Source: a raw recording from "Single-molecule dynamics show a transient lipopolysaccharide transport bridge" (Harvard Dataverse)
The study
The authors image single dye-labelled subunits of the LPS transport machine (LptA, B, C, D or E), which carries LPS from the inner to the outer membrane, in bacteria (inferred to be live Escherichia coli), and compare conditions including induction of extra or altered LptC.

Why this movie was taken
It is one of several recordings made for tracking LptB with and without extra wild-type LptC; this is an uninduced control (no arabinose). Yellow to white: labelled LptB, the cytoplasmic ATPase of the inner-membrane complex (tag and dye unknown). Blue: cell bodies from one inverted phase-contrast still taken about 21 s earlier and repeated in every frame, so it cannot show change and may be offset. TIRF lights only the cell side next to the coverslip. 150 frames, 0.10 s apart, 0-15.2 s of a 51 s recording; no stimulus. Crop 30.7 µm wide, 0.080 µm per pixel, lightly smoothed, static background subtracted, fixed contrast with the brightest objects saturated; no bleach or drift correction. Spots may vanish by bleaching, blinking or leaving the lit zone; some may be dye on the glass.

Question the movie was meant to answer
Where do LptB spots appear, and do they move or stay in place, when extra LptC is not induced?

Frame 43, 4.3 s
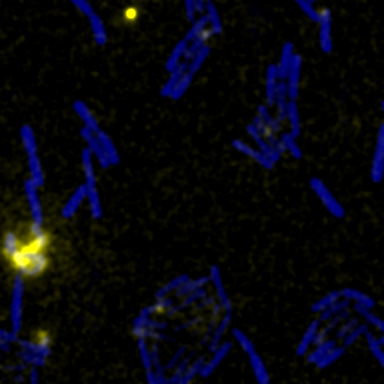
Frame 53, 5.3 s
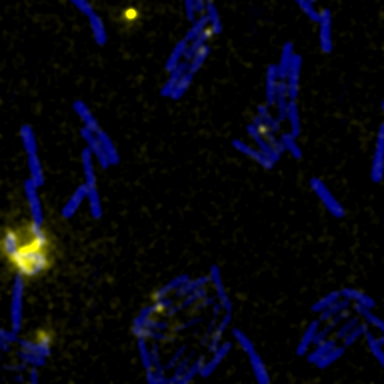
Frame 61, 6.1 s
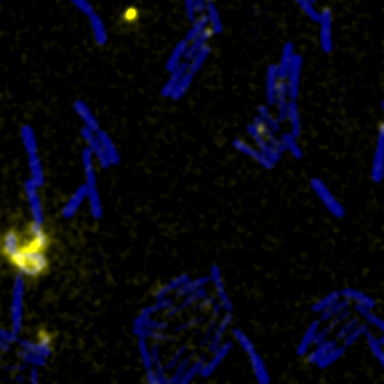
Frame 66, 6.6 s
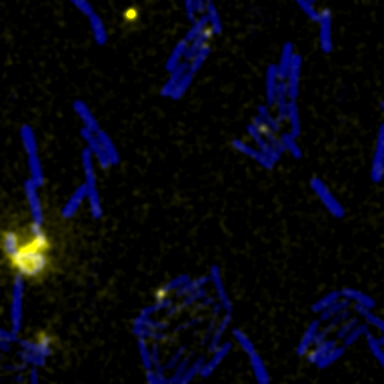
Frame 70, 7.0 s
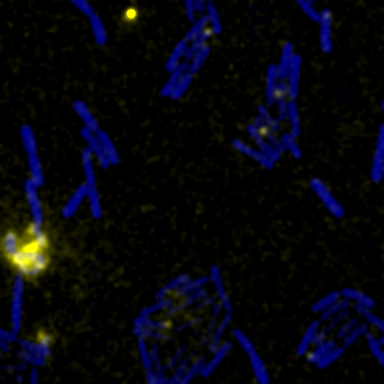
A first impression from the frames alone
Two LptB molecules wander, stop abruptly, hold for about 4.7 s and leave while still lit. Seen: both molecules go from steps of about 0.3 µm to scatter of about 0.03-0.1 µm within one to three frames, then move again while still visible. Established: LptB in a completed bridge should be pinned through LptD in the poorly mobile outer membrane, and an unbridged complex should diffuse. Inference: this is reversible capture on a seconds scale, with release, not dye loss, ending the hold. It would give both a binding and an unbinding event in the same molecule. The partner is not seen, and links across dim frames are not certain.

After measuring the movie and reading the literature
Two LptB molecules stop for five seconds, then leave
In one movie, two single molecules of a bacterial transport motor wander along the cell, stop for nearly five seconds, and move off still glowing; this fits a short-lived bridge to the outer membrane, an idea already in the source study's title, but the anchor is not seen and no equally clean case was found in five other movies.

The tests that would identify the anchor could not be run: there is no movie with LptA or LptD removed and none with LptD imaged alongside. The search for repeats came out against a general claim: 0 of 16 candidate holds in five other movies passed a strict test.

LptB is the cytoplasmic motor of the machine that carries lipopolysaccharide to the bacterial surface. If its complex docks with partners fixed in the outer membrane it should stop, and when the bridge breaks it should move again. The first reader saw this twice, and both events are there. Molecule A moves in steps of about 0.24 um, stays still for 45 frames with 23 nm scatter, and leaves in steps of about 0.26 um. Molecule B does the same around a 47-frame hold. They are 2 of 9 on-cell holds found in this movie.

While held, both are as still as a spot on the glass. At the observed tightness, a simulated diffuser with D of 0.01 um2/s or more never stayed this long in 2 million windows. The site is empty while the spot arrives and after it leaves, and 0 of 5000 time shifts at each site gave an unrelated entry and exit.

Some measurements go the other way. B dims for one frame on entry, arrives at 63% of its held brightness, is followed for only about four frames afterwards, and fails the strict automatic test, which A passes. A drops to 59% after leaving. Elsewhere, neighbouring spots imitate entry and exit in 4-28% of trials. Of 103 on-cell holds in six movies, 18 were flagged with movement on both sides and 25 vanished in place, so release is not shown to be the usual end of a hold.

Could processing have made this? The movie is a projection of a curved cell, lightly smoothed and enlarged twofold. Smoothing can merge two close spots, which matters only during the two or three crossover frames, and movement along the viewing axis could alter brightness. Neither creates a 45-frame hold. The crop was chosen for its spots and covers 15 of 51 s, which favours finding events and cuts long holds short.

The best explanation is reversible capture and release of these two molecules (about 95% for A, 85% for B). That the anchor is an Lpt bridge is inferred (about 65%). The idea is in the source title; the nearest paper opened, PMC12498426, cites its bridge lifetimes. What may be left is an illustration of entry and exit in the same molecule.

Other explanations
1. Separate emitters linked by chance. Against: empty site before and after, 3% nearby occupancy, 0 of 5000 time shifts at each site. For: brightness differences, B's dim frame 72. About 5% for A, 15% for B. At other hold sites the same null gives entry and exit by chance in 4-28% of trials (12% pooled in this movie), so automatic flags elsewhere cannot be trusted.

2. Chance lingering of a free diffuser. With the observed tightness (45 frames within 45 nm rms), 0 of 2 million windows for D of 0.01-0.15, 11 at 0.005, 12,425 at 0.002; an earlier looser test (88 nm) gave 130 of 300,000 at D = 0.02. Measured moving D is about 0.09-0.15, from few steps selected as moving. Chance under 1%. A switch to a very slow state (D about 0.001 or less) for another reason remains possible and merges with rival 3.

3. Capture by something else: partial bridge (LptC-LptA), cell-wall or envelope defect, aggregate, cell-end trapping, or brief sticking of the dye. Not tested. About 30%.

4. Dye on the glass throughout. Against: both arrive and leave along a cell. About 2%.

5. Drift or focus change. Total drift 24 nm. Under 1%.

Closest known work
PMC10842706 (source; could not be opened, title only): same proteins and data, and the same conclusion of a transient bridge.

PMC12498426 is the nearest paper opened (passages): it cites the source for in vivo evidence that LPS stabilises the bridge and extends its lifetime. Same: a bridge with a finite lifetime. Differs: in vitro assays and NMR, no tracking. What is left as new: entry and release seen within one track, for two molecules, and possibly already in the source.

PMC8727689 (not opened, abstract start only): LPS-dependent stability of the Lpt complex after degradation of components; no single-molecule dwell in what was read.

Opened and searched by keyword, no single-molecule dwell found: PMC13742822, PMC12738788, PMC13181209, PMC10794137.

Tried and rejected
- First montages were centred on wrong pixels; corrected in a check.
- First localisation control was mis-seeded; replaced by a glass spot.
- First automatic tracker split and doubled tracks and missed both events; the corrected one finds both.
- Treating the 16 flagged holds in other movies as repeats: rejected, 0 of 16 pass the strict test. My first draft counted one as a clean repeat; it is only similar by eye.
- Of three inspected by eye, 009 looks like a bright mobile and a dimmer static object, and ARA 008 is crowded.
- Off-cell false links in ARA 008: of 10 holds, 3 flagged entry and 1 exit.
- General claim that holds end by release: rejected. Of 103 on-cell holds in six movies, 18 were flagged with movement on both sides and 25 vanished with fewer than 3 later positions, which may be dye loss, blinking or a link failure.
- Comparing induced with uninduced counts, or fitting a rate: contrast and density differ, and two events are too few. The near-equal durations are treated as coincidence.
- The first diffusion simulation used a looser limit than the data; repeated with the observed tightness.

